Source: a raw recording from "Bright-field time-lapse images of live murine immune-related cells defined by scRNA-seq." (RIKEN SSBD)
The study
Single live mouse cells were filmed, then isolated with an automated cell picker and profiled by single-cell RNA sequencing, which assigned each cell its type. One set covers three cell lines (T cell, leukemia, hematopoietic progenitor); another covers primary blood CD4+ T, CD8+ T and B cells.

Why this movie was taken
It is one of many recordings in a collection pairing label-free movies with sequencing-defined cell types, and was not chosen for a particular event. The target cell was assigned to the leukemia line; the three lines were imaged as a mixture (inferred from the file name). Greyscale bright field, Nikon Ti2-E inverted microscope, 20x objective, one focal plane; brightness is optical contrast and depends on focus, not a reporter. 30 frames, 1 min apart, 0 to 29 min. Single panel, 32 x 32 µm crop, enlarged 4x to 0.08 µm per pixel, so fine detail is limited; fixed contrast, no frames dropped or averaged. The crop appears re-centred on the cell (inferred), so travel cannot be read. Any other cell in view is of unknown type. No treatment or stimulus is recorded; medium, temperature and substrate are unknown.

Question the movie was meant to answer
What do the shape, outline and internal texture of one cell of this type look like over about half an hour, and do they change?

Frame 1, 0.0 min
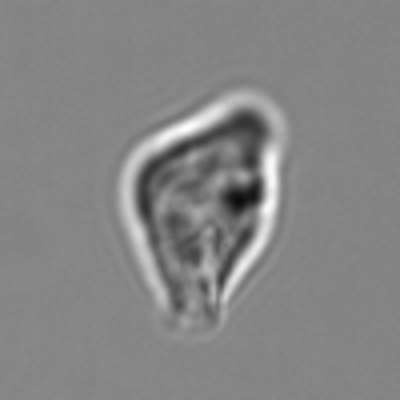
This is a single mouse leukemia-line cell, a transformed blood cell, whose shape is set mainly by its actin cortex. In leukocytes generally, myosin tension in that shell rounds the cell, while local actin polymerisation pushes the membrane outward, and adhesion decides whether protrusions hold. With no stimulus recorded, the movie asks how far this balance shifts by itself over half an hour, and whether outline and internal texture are stable traits of the cell type.

At the start the cell is polarised rather than round: about 19 µm long and 12 µm wide, it tapers from a broad, thick body to a narrow end. The strong edge contrast around the body fades at that tip, so the cytoplasm there is probably thin and spread on the substrate. It could be a lamellipodium-like front or an attached tail; one frame cannot say which, and the opposite blunt corner may also be a protrusion. Faint streaks running into the narrow end could be membrane folds or cytoplasm drawn out along the axis.

The mottled interior fits nucleus and organelles, but no nuclear border is clear. A compact dark body beside one flank may be a granule cluster, vacuole or surface fold. The continuous outline, without blebs, suggests an intact cell.

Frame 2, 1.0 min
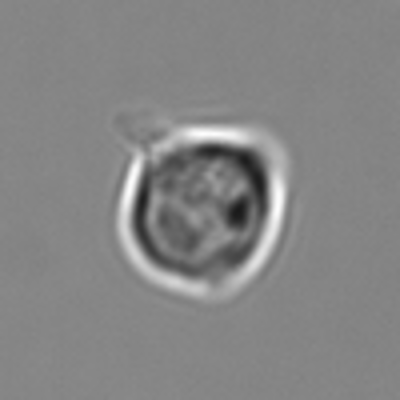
The cell has pulled in its narrow end and rounded up within a minute, so its polarity is labile even with no recorded stimulus. Its body shortens from about 19 µm to 14 µm and is now nearly as wide as long; a small break in the edge contrast near the old tip may be the remnant. Myosin contraction of the cortex, with loss of adhesion at that end, would explain this speed, though neither is visible.

On roughly the opposite side, the cell now carries a faint, flared sheet about 4 µm across, joined by a narrow neck. Its weak contrast suggests a thin, lamellipodium-like protrusion, probably actin-driven; a bleb would usually be rounder and more sharply outlined. The old end may therefore have been a retracting tail, but its collapse as a failed front is equally possible.

The dark body stays on the same flank, which argues against the whole cell simply having turned. It now sits clear of the edge, making a granule cluster or vacuole likelier than a surface fold.

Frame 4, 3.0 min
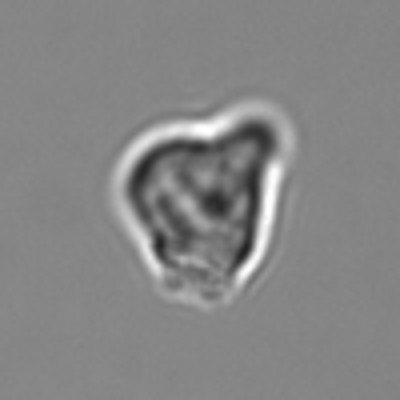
The cell keeps trying out protrusions rather than settling on one front. Its first sheet is gone by 2 min, when a smooth, thin-edged swelling at that site covers a fine inner line, perhaps a small bleb over old cortex, and a small knob sits farther round the flank. By 3 min both have gone, and a new thin, ruffled sheet about 6 µm wide has formed on the side of the old narrow tip. Turnover within a minute suggests local bursts of actin assembly that fail to adhere firmly. A front re-forming there weakens the idea that the old tip was simply a tail.

A thick, rounded lobe with a soft, broad rim stands on the side away from the new sheet from 2 to 3 min while its base broadens. Faint static marks in the background show the cell creeping about 2 µm each minute, broadly away from this lobe, whose outer edge moves inward by about 1 µm rather than outward. A part left behind by the advancing body, like the start of a uropod-like rear, therefore fits better than a bleb pushed out by cortical contraction.

The dark body stretches, then compacts and shifts inward from the flank, so it is an internal structure probably carried as the cytoplasm deforms.

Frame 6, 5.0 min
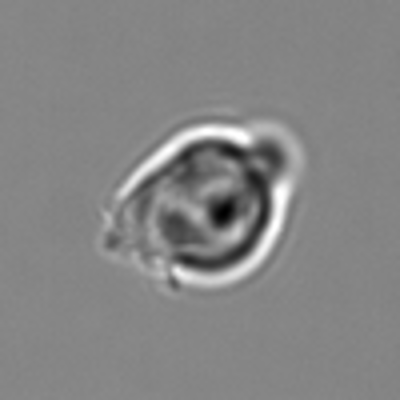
The cell is settling into a front-and-rear axis, though its front still comes and goes. The ruffled sheet is withdrawn by 4 min, when the body is a smooth oval with only a faint, thin edge at that end. By 5 min a broader ruffled sheet, about 8 µm across, has opened on the adjoining flank. Probably actin assembly restarted near the old site, biased by leftover polarity signals, rather than at random.

The opposite lobe almost merges into the body at 4 min, then stands out as a knob 3 to 4 µm wide, pinched off by a neck. Against the static background its outer edge stays within about 1 µm of the same place, so the knob reappears because the body beside it narrows, not because new membrane is pushed outward. That favours a uropod-like rear squeezed by cortical myosin over a second bleb at the same weak spot.

The dark body and a paler patch beside it keep roughly their spacing while the outline changes. They may be nucleoli or dense chromatin in one stiff nucleus, now a rival to the granule or vacuole reading; the darkening could be focus.

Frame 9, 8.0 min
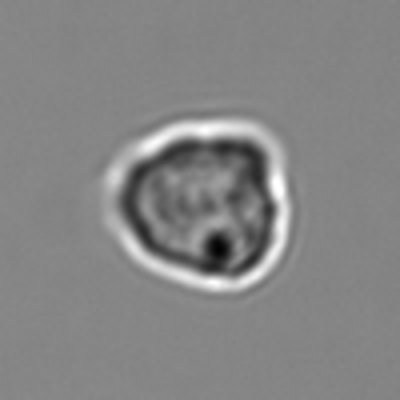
The cell goes through another stretch and collapse, so the front I described as settling did not hold beyond 7 min. The ruffled sheet retracts to a blunt end at 6 min while the opposite knob broadens into a cone continuous with the body. By 7 min the blunt end has drawn out into a thin, streaked sheet with a spike about 6–7 µm long, and the cell spans about 21 µm. By 8 min the spike and sheet are gone and the cone has relaxed, leaving a blunt-cornered body about 14 µm across.

The collapse is one-sided. Against the static background, the thin end advances about 4 µm up to 7 min and then withdraws about 6 µm, while the lobe end hardly moves in the final minute. This fits a poorly anchored front being pulled back toward the rear, probably by cortical myosin, better than a stretched tail letting go. The lobe's lasting, broad base favours a uropod-like rear over a bleb.

The dark body shifts about 3 µm to one flank and rounds up, while its companion patch is no longer distinct. That weakens the stiff-nucleus idea and favours a separate granule or vacuole, although rotation or focus could contribute.

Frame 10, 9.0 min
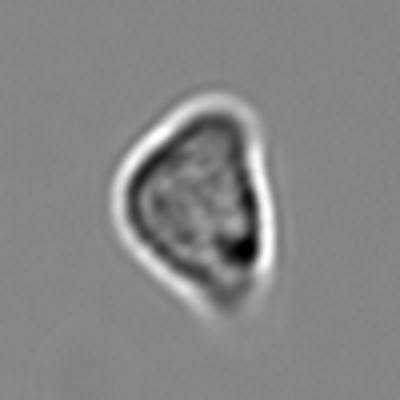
The cell breaks its symmetry again within a minute of rounding up, and this time it travels. It lengthens from about 14 to about 18 µm, close to its starting proportions, as one end draws into a taper whose edge contrast fades, so the cytoplasm there is probably thin and spread. The opposite end becomes a smooth dome without a knob.

Against the static background, the tapered side advances 7 to 8 µm while the opposite side draws in about 5 µm, and the cell's centre moves nearly 6 µm. The taper is therefore a leading end and not a tail held by an adhesion. It points well away from the 7 min front, so the cell has turned. Actin assembly at the tip, with the cortex tightening behind, could drive this.

The dark body moves about 2 µm to the flank at the base of the taper and spreads into a wedge, probably displaced as cytoplasm is drawn toward the tip. A paler patch is again beside it, so its loss at 8 min was weak evidence against a shared structure; rotation or focus may have hidden it.

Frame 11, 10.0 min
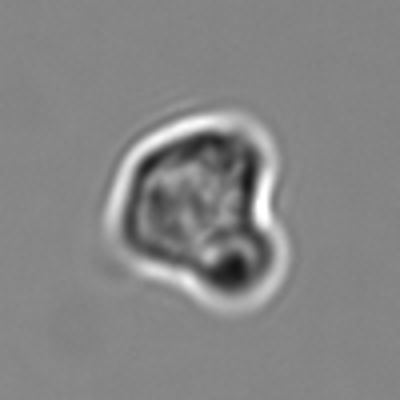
The cell converts its thin, tapered front into a thick, rounded leading lobe and keeps travelling. The faint tip is gone, and a strongly outlined lobe about 6 µm wide now sits there ahead of a broad waist, indented most sharply on one flank. Against the static background this end advances a further 3 µm or so, the opposite dome is drawn in by 4 to 5 µm and flattens, and the centre moves about 4 µm. Overall length falls from about 18 to 16 µm. Cortical myosin at the rear and waist probably pushes cytoplasm forward into the lobe; local swelling under a weakened cortex could look similar.

The dark body now lies inside the lobe, bordered by a paler arc and spot, while the mottled region, probably the nucleus, stays in the main body. This favours a cytoplasmic granule or vacuole over a nucleolus. New blebs usually lack organelles, so a lobe with this content looks more like a thickened pseudopod, or an older bleb that cytoplasm has refilled. Because it leads, it is not a uropod-like rear.

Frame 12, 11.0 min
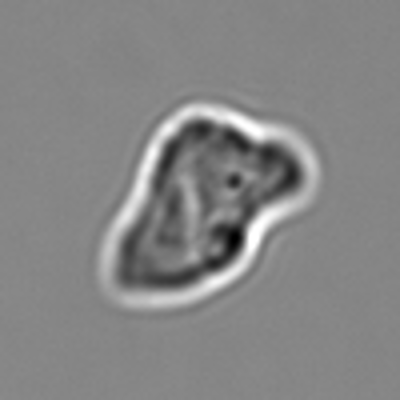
The cell turns and makes its fastest move so far, flowing out of its old position within a minute. The broad, blunt end is the new front: against the static background it advances about 10 µm and the cell's centre about 8 µm, so the new outline overlaps only about two fifths of the old. The body lengthens from about 16 to 19 µm. The 10 min lobe flattens into a smoothly curved flank, so the direction of outflow has swung round. The front's strong outline suggests a thick, cytoplasm-filled protrusion rather than a thin sheet, probably driven by cortical contraction behind it with actin assembly perhaps helping.

A rounded lobe about 6 µm wide projects at the trailing corner. It lies within ground the cell already occupied, so it is probably a rear left behind by the advancing body, on the same side as the 2 to 7 min knob, and not a new outgrowth.

The dark body shifts only about 2 µm relative to the cell and now curves around a paler spot, fitting a vacuole or granule cluster. A separate dark dot about 1 µm across and a pale internal band also become distinct, perhaps a granule and a nuclear edge or fold, though focus could reveal either.

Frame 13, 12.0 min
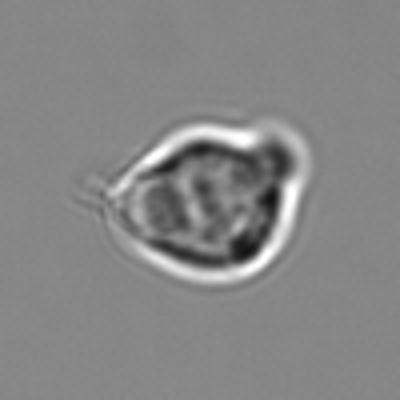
The cell keeps moving forward, by nearly 3 µm, and returns to a two-ended shape: the broad, blunt front narrows and the adjoining side draws out into a taper, roughly opposite the surviving lobe. Thin, forked streaks reach about 3 µm beyond the taper, where the strong edge contrast breaks up. They lie on the leading side, over ground outside the outline of a minute earlier, so filopodia or ruffles of a new actin-driven sheet are likelier than retraction fibres, although a sheet could have advanced and withdrawn between frames.

The lobe is drawn forward about 3 µm behind the moving body, narrows from about 6 to 4–5 µm and softens in outline. Cortical tension is probably squeezing it at the base, though part of it may have left focus. A knob trailing opposite a thin leading end repeats the 5 to 7 min arrangement and supports the uropod-like reading.

The pale internal band persists, now between a rounded grey compartment about 4 µm across near the taper and mottled material behind it. Focus alone is thus a less likely cause; a folded or lobed nucleus is possible. The dark body stays on its flank but spreads along the cortex, more like a deformable cluster than one rigid granule. The small dark dot is no longer distinct.

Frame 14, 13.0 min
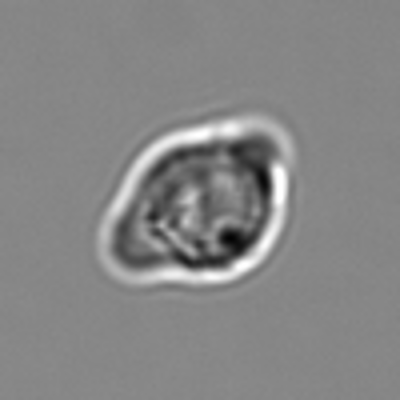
The cell replaces its thin taper with a thick, smooth leading lobe about 5 to 6 µm wide, slightly to one side of the old tip, much as it did between 9 and 10 min. Against the static background this end advances about 4 µm and the cell's centre about 2 µm. The forked streaks are gone, so whatever they were, they did not hold. Unlike the 10 min lobe, this one is nearly featureless, and fine parallel lines about 4 µm long cross its base. A bleb filling with cytosol at the front would look like this, with the lines perhaps being old cortex left behind, as in other blebbing cells; membrane folds or a nuclear edge are alternatives.

The opposite knob survives but broadens into a blunt corner as it is drawn about 2 µm forward, probably as its contracted neck relaxes. Its third minute trailing near that site favours a rear-like end.

Between the two ends, the mottled contents gather into a rounded mass about 10 µm across. The grey compartment and straight pale band are no longer distinct, weakening the lobed-nucleus idea. The dark body compacts to about 2 µm on the same flank, again bordered by a pale arc.

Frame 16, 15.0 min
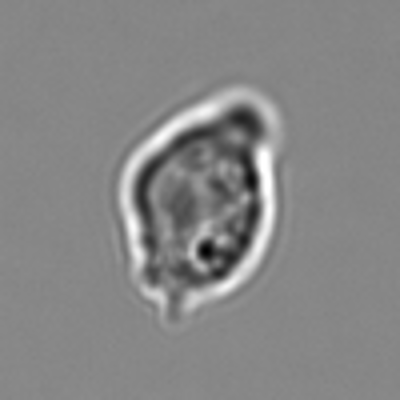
The cell draws back one leading lobe and starts another, while the opposite knob holds. By 14 min the bleb-like lobe is retracted and the neighbouring flank swells into a smooth, thin-edged dome, shortening the cell to about 15 µm with almost no net travel. A curved pale band behind the dome could be old cortex left by a bleb or a nuclear edge. By 15 min the dome is drawn in and the cell stretches to about 19 µm, with a spike about 1 µm wide at the end opposite the knob. Against the static background that end reaches about 6 µm onto new ground and the cell's centre follows by nearly 3 µm, so the spike is more likely a filopodium or narrow pseudopod of a new front than a retraction fibre.

The knob, now in its fifth minute, sharpens, probably as cortical tension tightens its base again. The cell moves away from it, as expected of a uropod-like rear.

The dark body moves inward, then toward the spike, becoming a compact, pale-rimmed spot beside smaller grains, so a vesicle or droplet is likely. A smoother area alongside is probably nucleus. Migrating leukocytes usually carry the nucleus forward but can place organelles ahead of it (PMC12307229), so grains near the leading end do not make that end a rear.

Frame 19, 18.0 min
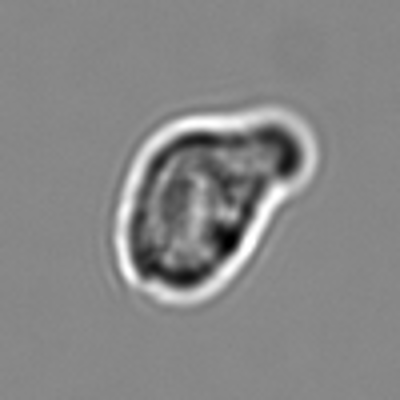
The cell builds its most front-like protrusion so far, then moves its body into it. By 16 min the 1 µm spike is replaced by a faint, forked sheet about 6 µm across. By 17 min this is a broad tongue, stretching the cell to about 23 µm, its longest yet; against the static background the tip advances about 9 µm and the cell's centre about 7 µm. That widening fits actin assembly. By 18 min the end is smooth and blunt and the cell is about 18 µm long, yet the front has not withdrawn: it gains about 2 µm more while the rear is drawn forward by 6 to 7 µm. The tongue is therefore filled by the advancing body, so adhesion was probably firm enough for cortical contraction at the back to pull the cell forward.

The opposite knob persists and trails throughout. Its neck is tight at 16 min, then opens as textured cytoplasm fills its base, leaving a bent lobe. Six minutes is long for a bleb, and its trailing position supports a uropod-like rear.

The dark body, a compact sphere at 16 min, ends up wedged against the flank. A grey oval opposite, with a pale band between at 18 min, may be a nucleolus or nuclear lobe.

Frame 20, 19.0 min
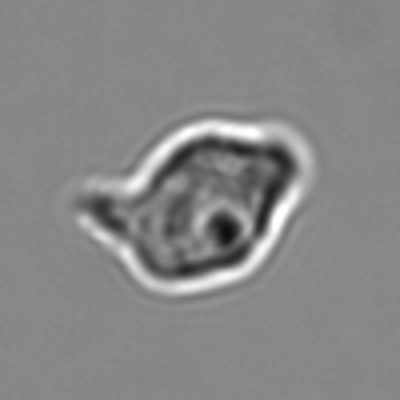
The cell keeps travelling and turns slightly, leading with a new process. A narrow extension about 4–5 µm long and 2–3 µm wide now projects from the formerly smooth flank beside the old tongue site, its edge contrast fading at the tip. Against the static background the leading edge gains between 5 and 6 µm, and the cell's centre moves about as far, in the process's general direction. It is therefore probably a new actin-driven pseudopod, since nothing visible marked the site at 18 min, and not a small adhesion drawn into a tail.

At the other end, the rear is drawn forward about 6 µm and the bent lobe shrinks into a blunt corner as its neck opens, so its contents have probably flowed back into the body. The corner persists, as it did at 13 min, so this end keeps its role as the rear although its uropod-like shape comes and goes.

The dark body separates from the cortex and rounds up to a sphere just over 2 µm across with a complete pale rim. That favours a vesicle, droplet or vacuole, wedged against the flank at 18 min rather than anchored there. The grey oval persists, though narrower, so focus flicker alone is a less likely explanation for it.

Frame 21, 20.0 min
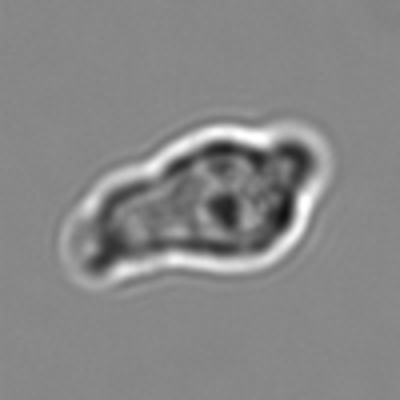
The cell stretches into its clearest front-and-rear shape since the 17 min tongue, lengthening from about 18 to 21–22 µm while its body narrows. The slim process is replaced by a thick extension about 7–8 µm wide with a faint, thin-edged fringe at its tip. Against the static background this end advances about 6 µm, the rear follows by about 2 µm and the centre moves between 3 and 4 µm. Actin assembly probably broadened the process into a front, with cytoplasm flowing in behind.

The opposite corner pinches into a knob 3–4 µm wide again, so cortical tension has probably tightened there. Fine grains gather behind its neck, while smoother grey material, possibly nucleus, lies toward the extension. That order, a nucleus ahead of the organelles, is usual in migrating leukocytes (PMC12307229) and agrees with the knob trailing as a uropod-like rear.

The dark body moves away from the flank and becomes a paler-rimmed wedge, so 19 min's sphere was not a fixed shape. A deformable vacuole or cluster fits better than a rigid droplet, though rotation or focus could contribute. The grey oval is no longer distinct.

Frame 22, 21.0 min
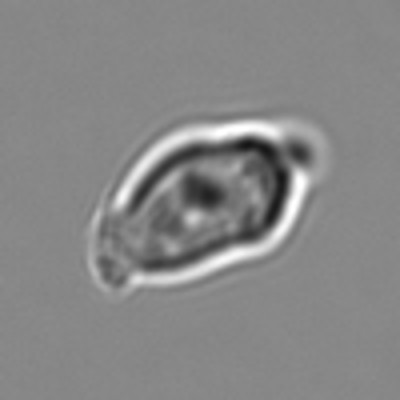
The cell keeps its front while emptying its rear. The thick extension fills out and its waist disappears, leaving a body about 10–11 µm wide. The tip fringe broadens to about 8 µm, with faint speckles that may be ruffles. Actin assembly probably maintains this thin edge while cortical contraction drives cytoplasm into the space behind it. Against the static background both front and rear move forward by 1 to 2 µm, so the cell is still travelling but has slowed from the 3 to 6 µm per minute of the previous two minutes.

The opposite knob shrinks to a small remnant, with its dark core only about 1–2 µm across, and the body's strong edge now runs almost continuously behind it. Its contents were probably squeezed back into the body, leaving a rear tip; its soft, broad rim means it may also have lifted out of focus, and separation as a fragment is possible, though no gap is clear. Its trailing position supports the rear-like reading.

The dark body shifts about 2 µm toward the front and broadens beside a bright spot. That fits a deformable cluster or vacuole carried by flow, though focus could change its shape.

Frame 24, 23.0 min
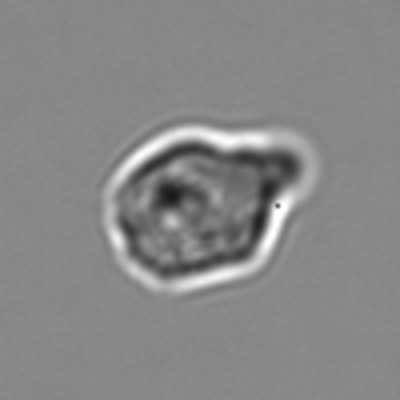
The cell loses its thin front in two steps and stops travelling, without the full rounding seen at 8 min. By 22 min the speckled fringe has gone and a smooth, weak-edged dome caps this end, shortening the cell from about 21–22 to 18 µm. Against the static background the front withdraws about 2 µm, and over both minutes the cell's centre moves less than 1 µm each minute. By 23 min a strong edge surrounds the now angular body. Actin assembly at the tip probably stopped and cortical tension then drew the end in. The dome could instead be a brief pressure-driven swelling, but the texture inside makes a freshly formed, organelle-free bleb less likely.

The opposite knob survives and refills, becoming a lobe about 4–5 µm wide and openly joined to the body. This rules against my 21 min suggestion of a separating fragment. Its survival through loss of the front favours a locally persistent rear-like cortex, although relaxation of its neck could simply let cytoplasm back in.

The dark body swings toward one flank, then back inward with a curved extension, while a pale spot stays about 2 µm away. Their pairing suggests linked contents, such as a vacuole cluster; a nuclear pair remains possible.

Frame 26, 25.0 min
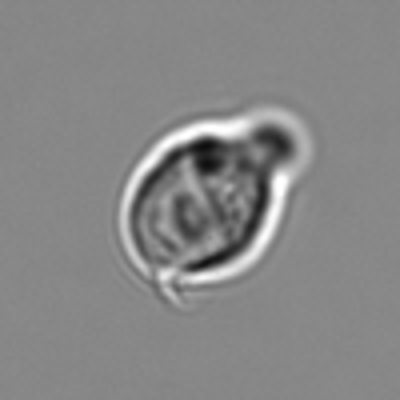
The cell briefly re-forms a thin front and loses it again, while its knob stays. At 24 min the end opposite the knob is rounded, with a faint edge; by 25 min a strong edge encloses a smooth oval body, leaving a bent process about 2–3 µm long near that end. The process reaches ground that the cell did not cover a minute earlier, so it belongs to a fresh protrusion: either a filopodium, as the 15 min spike preceded a sheet, or a fibre left as that protrusion drew back. Net travel is only about 1.5 µm per minute.

The knob tightens to a rounded head about 4–5 µm wide. A dark band crosses its base at 24 min, probably contracted cortex or a membrane fold, then disappears as texture again joins knob and body.

A straight pale band about 5 µm long now separates smoother material, containing a dark oval, from fine grains near the knob. A nucleus with a nucleolus, bordered by a nuclear edge or fold, is likely. The dark body moves from the front half to the flank near the knob, on the granular side. This order favours a rear-like knob and weakens the 23 min nuclear-pair option, though rotation or focus could contribute.

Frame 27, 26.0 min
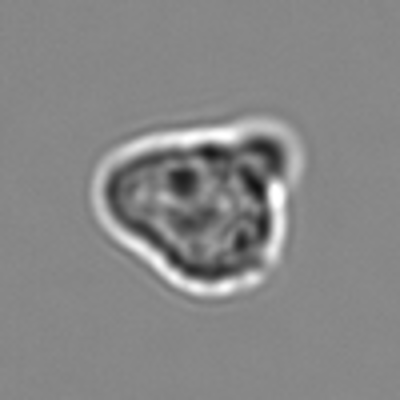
The cell shifts its outward push to a neighbouring flank, turning the smooth oval into a blunt triangle. A thick, rounded lobe about 6–7 µm wide now bulges about 3 µm onto new ground beside the site of the bent process, which has gone without a sheet replacing it. The edge draws back about 2 µm on another side, so the cell's centre moves only about 1 µm. A failed filopodium and a retraction fibre that let go both fit the lost process. The lobe's strong, continuous edge and textured interior suggest cytoplasm driven in by cortical contraction rather than a thin actin sheet or a fresh, organelle-free bleb.

The knob persists but flattens toward the body, and a dark band again crosses its base as at 24 min, probably recurrent cortical tightening or a fold.

The dark body leaves the flank by about 2–3 µm toward the lobe and becomes a pale-rimmed sphere roughly 2 µm across, so it is mobile, most like a vacuole or vesicle cluster. The straight pale band is lost and the grey oval blurs, so the nucleus-front, granules-rear order I read at 25 min was transient or depended on orientation and focus.

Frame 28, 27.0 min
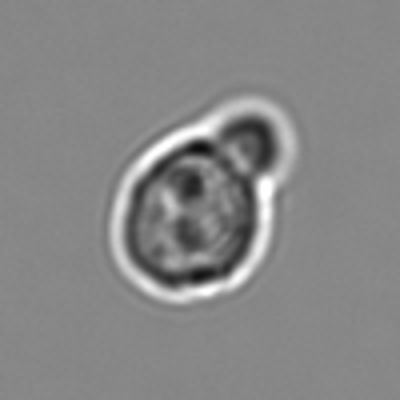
The cell rounds up again and its persistent knob becomes sharply marked off. The lobe that bulged at 26 min is drawn in, leaving a nearly round body about 12 µm across, while the knob becomes a smooth dome about 5–6 µm wide. Against the static background the knob's outer edge does not move outward; the body withdraws from one flank by nearly 3 µm and edges about 2 µm away from the knob. The knob therefore stands out mainly because the body rounds and moves off it, with only slight widening. General cortical contraction, tightest at the neck, would produce this, while a bleb inflated by pressure should push outward.

A dark line now continues the body's contour across the knob's base, with a paler interior beyond it. A tight neck or membrane fold is the simpler reading; old cortex left under a lifted membrane, as in blebs of other cells, remains an alternative.

The dark body changes little in position but gains a grey extension, and the grey oval becomes a clearer patch about 4 µm away. With pale arcs partly enclosing both, two nucleoli in one rounded nucleus become plausible again, weakening my 26 min vacuole preference. The dark body's earlier wandering still argues against it.

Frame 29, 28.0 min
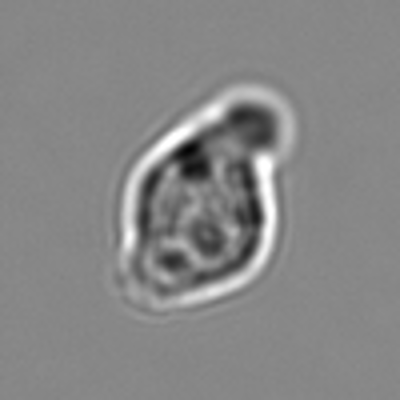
The cell relieves the rounding of 27 min by stretching along its established axis, from about 18 to 20 µm overall, while the knob's base opens. The dark line across that base is gone and grey material runs from body into knob. If the line was old cortex under a lifted membrane, its breakdown would do this, as in other blebbing cells, but a relaxing neck fits equally well. The knob's head narrows to about 4–5 µm and leans outward.

At the opposite corner the strong edge breaks into a faint fringe about 3 µm wide, probably a new actin-driven front starting where earlier sheets formed. That again makes the knob rear-like.

The dark body presses against the flank near the knob, and the grey patch, now ring-like, lies about 6 µm from it instead of 4. This weakens my 27 min idea of two nucleoli in one rounded nucleus, unless the nucleus deformed or rotated. A second dark spot near the new fringe, faint before, gains a pale rim; a vesicle or nuclear lobe is possible, though focus may have sharpened it.

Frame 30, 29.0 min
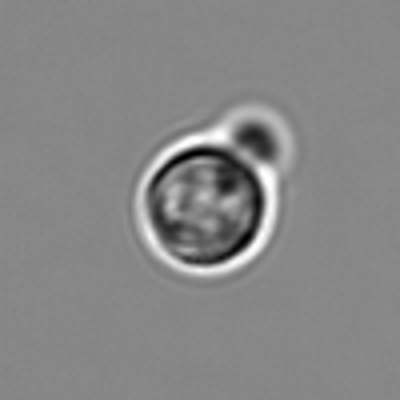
The cell ends the movie with its most complete rounding, losing the new front within a minute. The faint fringe is gone, the body is almost a circle about 11 µm across, and overall length falls from about 20 to 15 µm. The collapse is one-sided: against the static background the front withdraws about 4 µm while the knob's edge shifts less than 1 µm, so the body is drawn back toward its rear. The footprint shrinks by about a third, so the cell has probably grown taller as cortical myosin tightened and weak adhesions at the front let go; volume loss is not needed to explain this. Mitotic rounding is possible, but earlier collapses reversed within minutes.

The knob survives, and a dark contour again separates it from the body. Its return after one minute favours a tightening neck over the old-cortex idea I raised at 27 min, although repeated blebbing could look similar.

The dark body now lies just inside the knob's base, while the ring-like patch and pale-rimmed spot are no longer distinct, through rearrangement or focus. Over half an hour, outline and texture both proved changeable, and the cell crawled about 50 µm, mostly in two bursts; the trailing knob and wandering dark body were the most persistent features.

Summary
This leukemia-line cell is crawling: it keeps one end as its rear while its front forms, fails and re-forms. Probably, actin assembly extends thin edges, cortical myosin pulls in weakly held ones and drives cytoplasm into lobes, and contraction at the back moves the body when a front holds; none of these was labelled. Measured against a faint static background pattern, the cell ends about 50 µm from its start. Two bursts make most of this, about 15 µm from 8 to 12 min and 20 µm from 16 to 20 min, at up to about 8 µm per minute. Between them it tried sheets and lobes with little progress, including a stretch to about 21 µm at 7 min that was pulled back at 8 min. The first burst began with a turn: a taper at 9 min became a leading lobe at 10 min, then the cell swung round. A tongue at 17 min (about 23 µm) was not lost but filled by the advancing body at 18 min. The front of 20–21 min stalled by 22 min, and brief attempts followed at 24 and 28 min. A lobe or knob stood on the same side from 2 to 7 min and again, sometimes as a blunt corner, from 11 min to the end; all but one of the steps longer than 2 µm pointed away from that side. At 29 min the body was almost circular, with the knob still attached.

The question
The movie answers clearly for this cell and only partly for its type. The outline changes greatly, often within a minute: tapered at 0 and 9 min, oval with knob and spike at 15 min, angular with a broad lobe at 23 min, and round with a pinched knob at 29 min. The texture stays mottled, but its arrangement changes, and a compact dark body is recognisable in most frames while changing position and form. Rotation and focus contribute to an unknown extent, and the nucleus is never securely outlined. Other cells of the same dataset show that this behaviour is neither shared by all leukemia cells nor unique to them: one leukemia cell also crawls with a knob, another stays a rounded oval and moves about 16 µm, a third recording shows cells that stay round for most of it, and a hematopoietic progenitor carries a similar knob. So shape and motion over half an hour reflect the cell's migratory state at least as much as its type.

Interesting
1. The cell alternates between bursts and pauses with no recorded stimulus. Some shortenings are failed fronts pulled back (8, 22 and 29 min); others are the rear catching up during travel (10 and 18 min), which look the same in a re-centred crop. The displacements are measured and agree over one- and two-minute intervals, while a nearly still T cell in the dataset gives only 1.4 µm net. Excitable actin–myosin activity with variable adhesion is a guess. Image every few seconds with actin and myosin reporters, inhibit Arp2/3 or ROCK, and vary substrate adhesiveness.

2. The knob trails. Its outer edge is drawn along or stays in place and hardly ever pushes outward, even when it looks swollen (27 min). That favours a uropod-like rear over repeated blebbing; its soft, broad rim suggests it sits at a different height from the body. Polarised leukocytes normally have a uropod at the rear (PMC2808253). Label ezrin, myosin and membrane: a uropod should be ezrin-rich, whereas a new bleb should initially lack cortical actin.

3. The dark body wanders and sometimes gains a pale rim (15 min). A vacuole or vesicle cluster is my weak preference over a nucleolus; its continuity between frames is inferred. Use DNA, lysosome and lipid dyes with z-stacks.

